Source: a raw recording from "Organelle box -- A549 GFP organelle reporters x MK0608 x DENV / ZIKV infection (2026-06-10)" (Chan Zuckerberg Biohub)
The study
Live A549 human lung adenocarcinoma cells carry one GFP organelle marker and one mCherry virus reporter. Wells combine MK-0608, an inhibitor of viral genome replication, or its solvent DMSO with no infection or infection by dengue (DENV) or Zika virus.

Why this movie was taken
It is one field of the uninfected, DMSO-treated control (well 07), for comparison with infected and drug-treated wells; nobody selected it for what it shows. Top left: GFP-G3BP1, a stress granule marker. Top right: label-free phase, one plane. Bottom left: mCherry pAL40, a DENV infection sensor; from general knowledge, not the record, such sensors are anchored in the endoplasmic reticulum and move into the nucleus when the viral protease cuts them. Bottom right: merge, GFP green, mCherry magenta. Spinning-disk confocal, 0.352 µm per pixel. Only 4 frames, at 0, 6, 12 and 18 h after the first; cells can move, divide or detach unseen between them. GFP is a maximum projection that may not span the whole cell depth. Fluorescence is reduced in size, at gamma 0.7 and fixed contrast, and the brightest parts can saturate. Bleaching, drift and focus are uncorrected.

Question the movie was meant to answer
Without virus or drug, how are G3BP1 and the sensor distributed in the cells, and does either, or the cell layer, change over 18 h?

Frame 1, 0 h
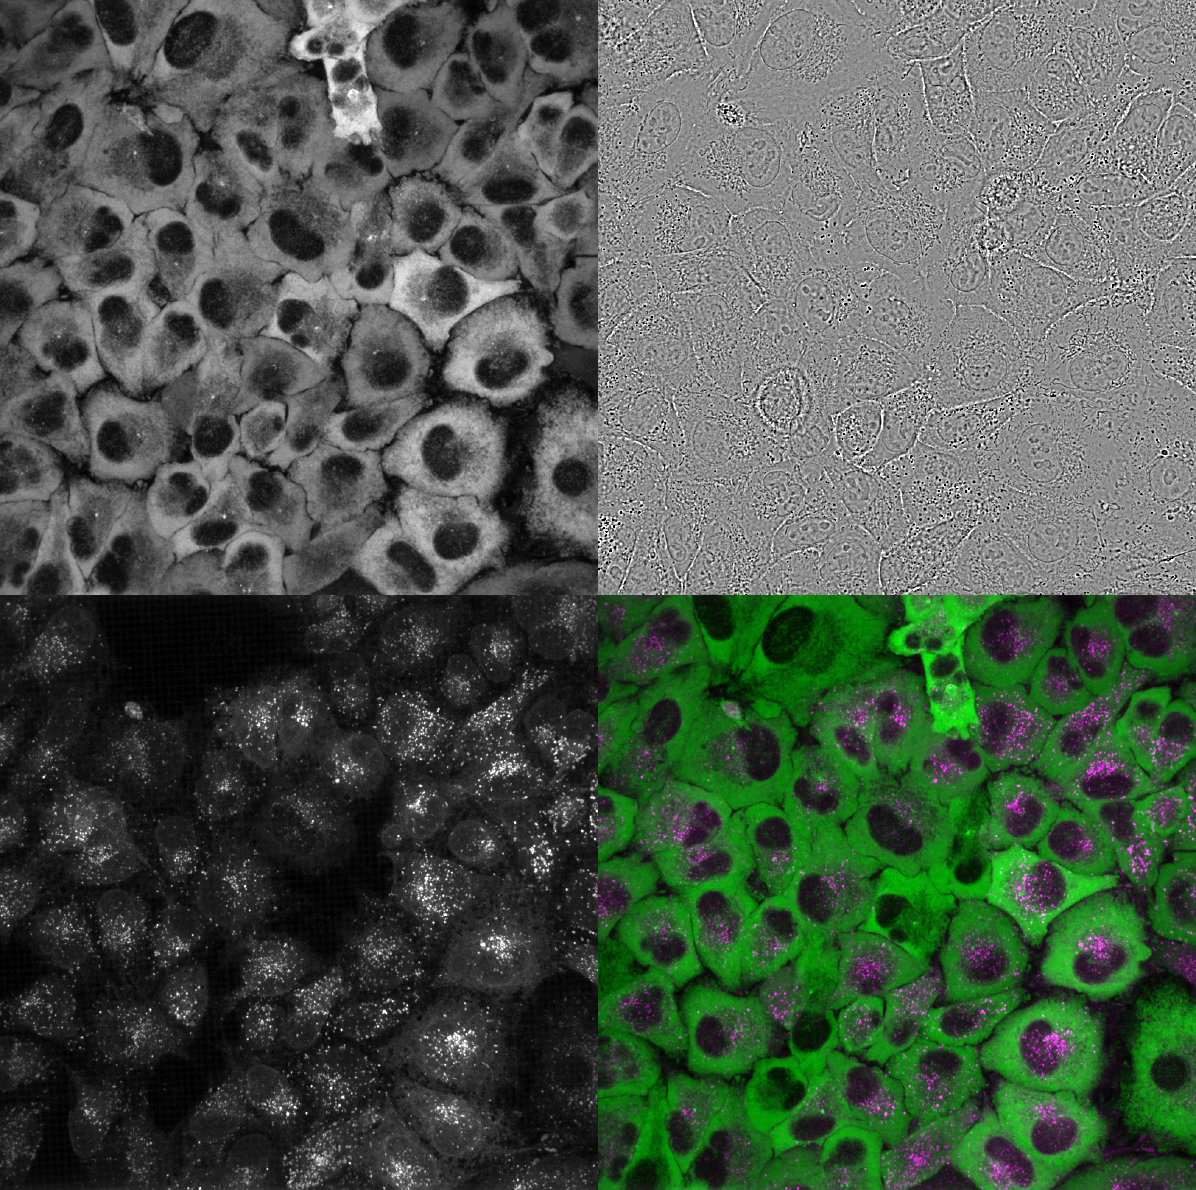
These A549 cells form a nearly confluent epithelial layer and are at rest with respect to both reporters. G3BP1 is an RNA-binding protein; when stress stalls translation initiation, released mRNAs help it condense into stress granules. Here it is spread through the cytoplasm and largely excluded from the nuclei, as expected of cells that are translating normally. A few cells hold one or a few small bright dots, too sparse for a general stress response. G3BP1 level differs between neighbours, probably through uneven reporter expression; the brightest cells, narrow and adjoining, each hold several G3BP1-poor spaces, at least some with nucleoli in phase, so they are probably lobed or multiple nuclei. The layer is also dividing: one rounded cell overlies a dim, even patch of G3BP1 with no dark nucleus, which fits mitosis, when the nuclear envelope opens and cytoplasmic protein mixes in.

The sensor should sit in the ER until viral protease frees its mCherry to enter the nucleus. Its faint haze extends through the cytoplasm and outlines many nuclei with a thin rim, as ER continuous with the nuclear envelope would, and no nucleus is evenly filled, which fits the absence of virus. The strongest signal, though, is puncta clustered beside nuclei. Lysosomes are a likely site, because mCherry stays fluorescent there (PMC3931630), but no lysosome marker tests this. Some cells carry little sensor and could not report infection well.

The control now asks whether time, crowding and imaging alone alter either pattern or the layer.

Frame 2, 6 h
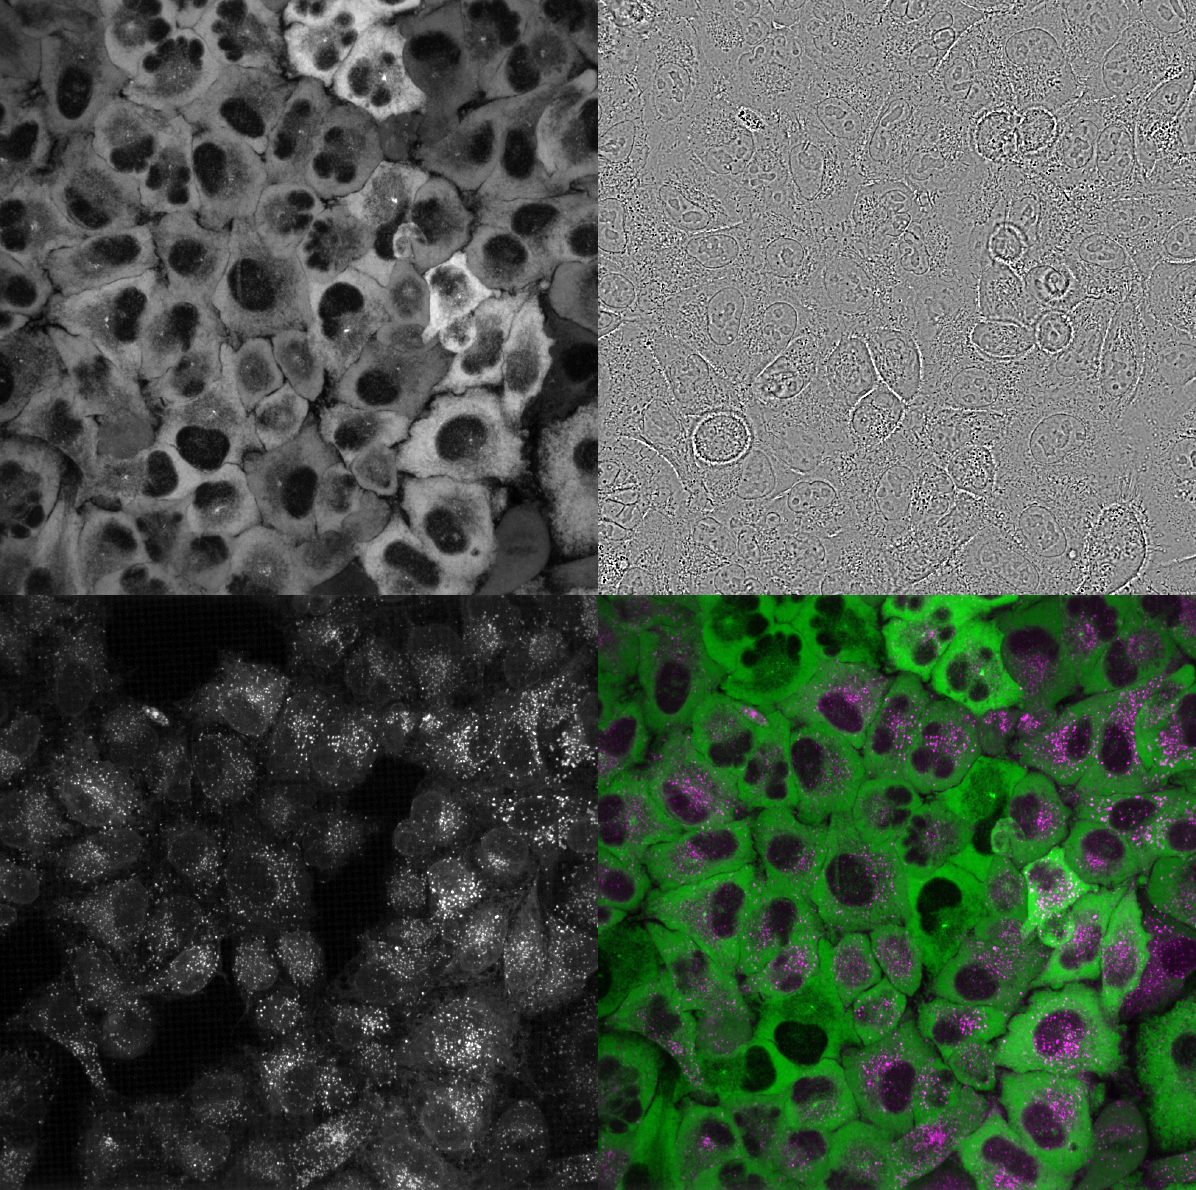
The layer keeps renewing and rearranging without a general stress response. Neighbours have shifted, and two touching rounded cells in phase are probably daughters of a recent division. Elsewhere, a large rounded cell again overlies a dim, even patch of G3BP1 with no dark nucleus, as a mitotic cell would, though it may lie partly outside the GFP projection. The clearest mitosis is a rounded cell beside a gap in the layer, still held by thin retraction fibres: its even G3BP1 is crossed by one narrow, poorer bar, and sensor puncta mostly avoid the same band, as expected where condensed chromosomes line up in metaphase. A few small, bright rounded bodies could instead be dying cells or fragments.

G3BP1 stays diffuse in interphase cells, with only sparse dots as before. The sensor remains punctate and shows no clear shift into nuclei, so six hours of culture and imaging have not mimicked infection.

More cells now show clustered, G3BP1-poor lobes. They are very probably lobed or multiple nuclei rather than vacuoles, because many have an envelope-like outline and nucleoli in phase, and in a dengue-infected well of this experiment released sensor fills nuclei of the same shape. Faulty divisions may produce them, or the organelle-rich cytoplasm beside the nucleus may indent it. The very bright cells have spread and still carry such nuclei, so their earlier narrow shape was probably temporary.

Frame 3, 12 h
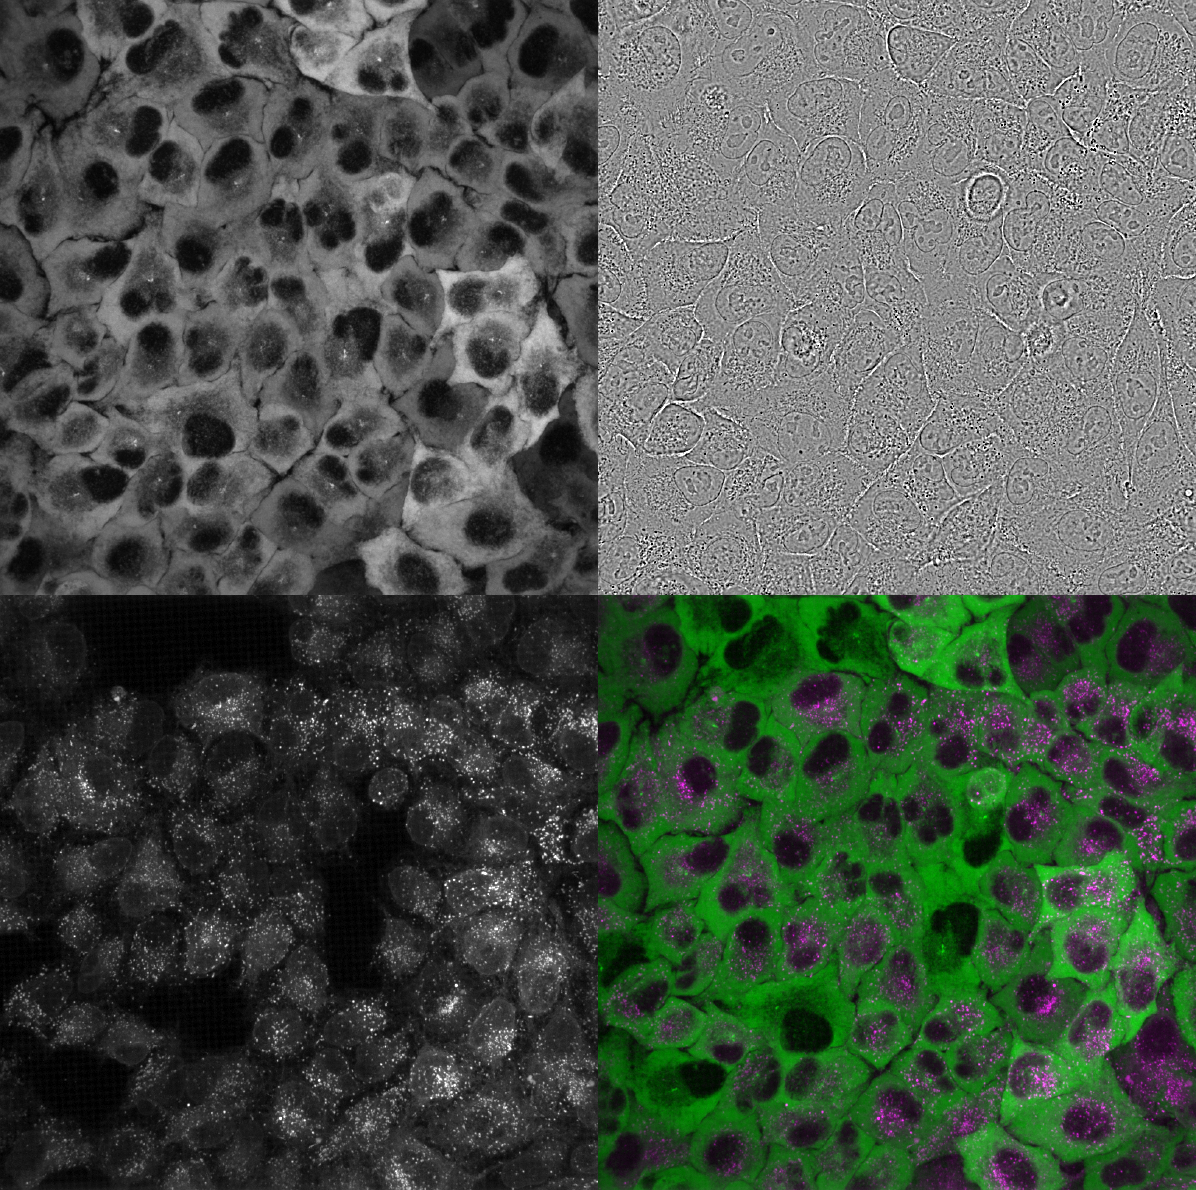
The layer has become flatter and more continuous. Fewer rounded cells stand proud in phase, and several sites of rounding at 6 h now hold spread cells. Where a rounded cell covered the even G3BP1 patch, there are small interphase cells with G3BP1-poor nuclei. This fits completed mitosis, nuclear envelope reassembly and respreading, though the division was not seen. Beside the bright lobed cells, where one G3BP1-dim cell with a single nucleus lay at 6 h, two G3BP1-dim cells now sit side by side with a nucleus each. Their matching low expression makes them probable daughters. A rounded cell with internal vesicle-like compartments still overlies a brightly labelled neighbour. It may be dying, extruded or engulfed; one time point cannot tell.

G3BP1 remains diffuse, so crowding has not triggered a general stress response. Many cells carry only one or two bright dots beside the nucleus, unlike the numerous scattered granules typical of acute stress. They may mark a centrosomal or other juxtanuclear structure.

Sensor puncta still gather near nuclei without clear nuclear accumulation, and sensor-poor patches persist, probably reflecting stable expression differences. The brightest G3BP1 cells look dimmer, which spreading or bleaching could explain.

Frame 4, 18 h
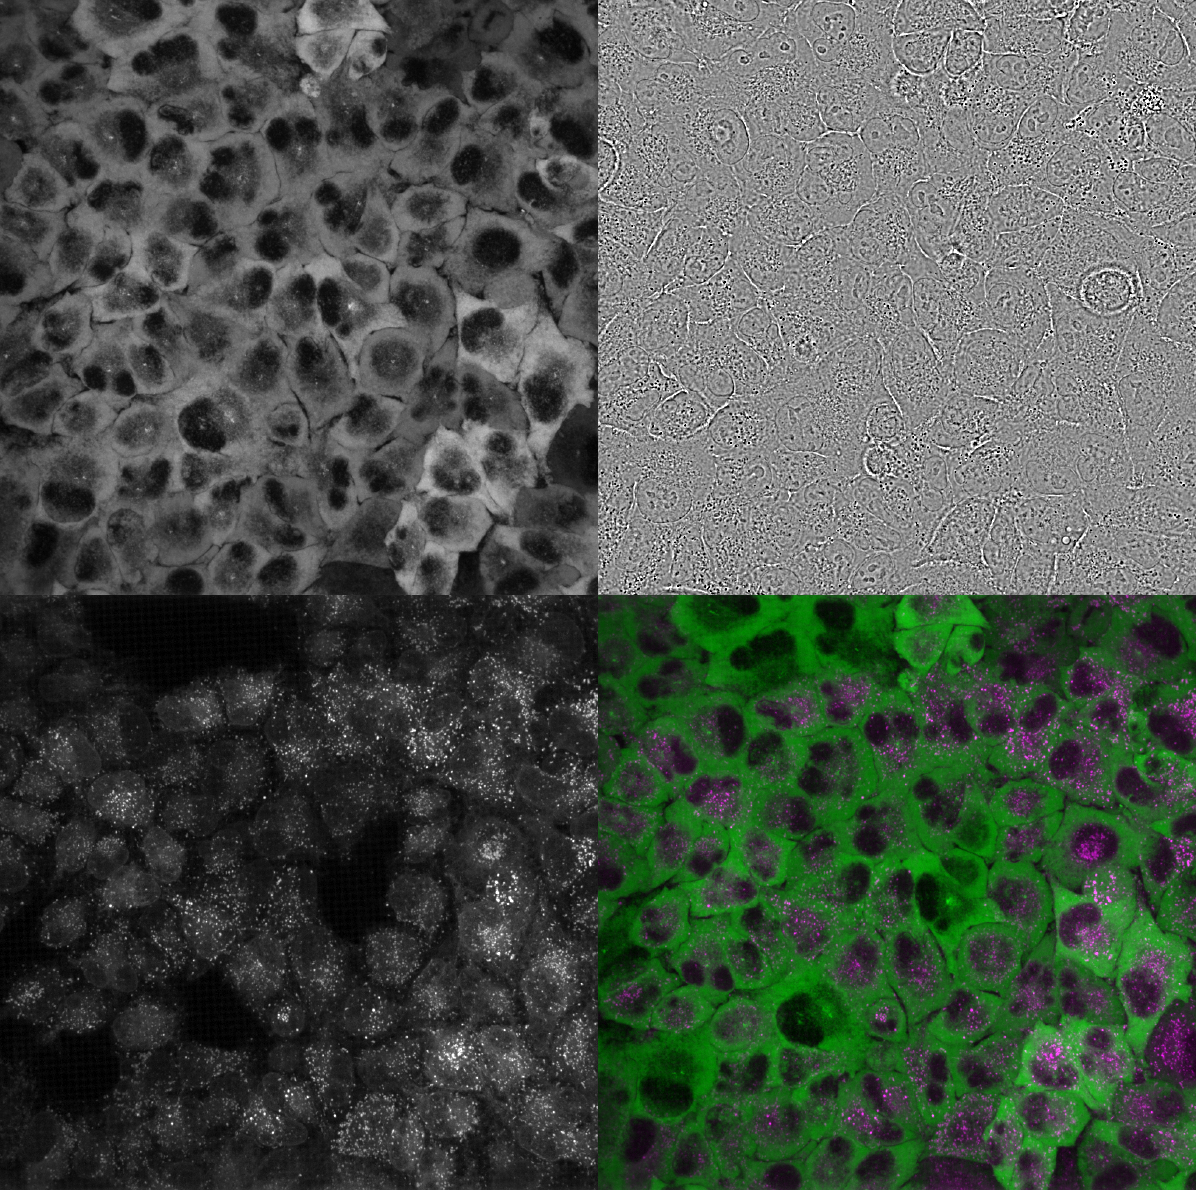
The layer keeps turning over as cells divide, move and round up. One large rounded cell stands proud in phase over an even G3BP1 patch with no dark nucleus, the pattern of earlier mitotic candidates. A second, G3BP1-dim rounded cell is crossed by a dark, slightly curved bar, as expected of a metaphase chromosome plate, so mitosis is still continuing. In the patch of brightest G3BP1 expression, about three or four bright cells have given way to a cluster of about five smaller ones, as division would produce, though migration could contribute. Across the field the result is crowding: nuclei number roughly a third to a half more than at 0 h, and cells are smaller. A compact bright group elsewhere shows rounded outlines and G3BP1-poor spaces that may be nuclei; it could be retracting, dying or newly divided.

G3BP1 stays diffuse, and bright dots have not multiplied. One sensor-poor cell has a conspicuous juxtanuclear dot, so mCherry bleed-through cannot explain it, but a solitary dot is no general stress response.

Sensor puncta overlie some nuclei without evenly filling them, probably lying above or below. Over 18 h, the control layer proliferates and remodels without a widespread stress-granule response or clear sensor activation. In a dengue-infected well of the same experiment, by contrast, sensor fills most nuclei and many cells carry scattered G3BP1 granules by this time, so both reporters can respond.

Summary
These uninfected A549 cells form a nearly confluent, proliferating layer. In unstressed cells G3BP1 stays soluble in the cytoplasm; stalled translation would help it condense with mRNA into stress granules. The sensor should stay outside the nucleus until viral protease cuts it. At 0 h both reporters looked resting: G3BP1 was diffuse and excluded from nuclei, and the sensor was mostly juxtanuclear puncta over a faint haze that rims many nuclei, while one rounded cell with evenly mixed G3BP1 was probably in mitosis. By 6 h neighbours had shifted, and a touching rounded pair, another evenly labelled rounded cell and one crossed by a metaphase-like bar pointed to division. At 12 h the layer was flatter; spread cells with G3BP1-poor nuclei lay where a rounded cell had been, and one G3BP1-dim cell had apparently become two. At 18 h a further rounded cell, another metaphase-like bar and more numerous, smaller cells showed proliferation continuing, although no division was seen from start to finish. Some rounded bodies may instead have been dying. Through all this, both reporters kept their basic distributions.

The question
The movie answers it largely, for this field. In all four frames G3BP1 is diffuse and cytoplasmic with sparse dots, and sensor-positive cells carry extranuclear or overlying puncta without nuclear filling. Sensor haze over nuclei stays about equal to that beside them (median ratio 1.0 to 1.2), against 12 to 18 at 12 and 18 h in a dengue-infected field, where scattered G3BP1 granules are also obvious at 18 h. Neither pattern switches over 18 h, whereas the layer changes: mitotic rounding appears at 0, 6 and 18 h, the layer is flatter at 12 h, and nuclei become roughly a third to a half more numerous. G3BP1 dims by about a quarter across the whole field, not only in the brightest cells, and another field of this well dims similarly; bleaching, or lower reporter content as cells divide, could explain it. Sensor puncta also weaken slightly while the haze rises a little, without entering nuclei. Brief stress granules between frames would be missed, a trace of nuclear sensor under the haze cannot be excluded, and sensor-poor cells report little. A second field of the same well looks alike, but it is not an independent replicate.

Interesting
First, many cells have clustered, G3BP1-poor lobes in every frame, more often from 6 h than at 0 h. I am fairly confident they are lobed or multiple nuclei: many show nucleoli in phase, and released sensor fills the same shapes in a dengue-infected well. Faulty divisions or indentation by the crowded juxtanuclear cytoplasm are guesses about the cause. A DNA and lamin stain, with imaging every few minutes, would separate these.

Second, some cells carry one or two bright G3BP1 dots beside the nucleus, including a sensor-poor cell at 18 h. They might be centrosomal, small condensates or reporter aggregates; the dots are clear but their identity is not. Staining for pericentrin and endogenous G3BP1, plus cycloheximide, which dissolves stress granules, would separate these.

Third, the sensor's strongest signal is puncta, while groups of neighbouring cells stay sensor-poor. Lysosomal turnover is plausible, since mCherry stays fluorescent in lysosomes (PMC3931630), and clonal silencing is a guess for the dark patches. LysoTracker or LAMP1 would test the first; sorting sensor-poor cells, measuring reporter DNA and mRNA, and infecting them would test the second and reveal missed infections.

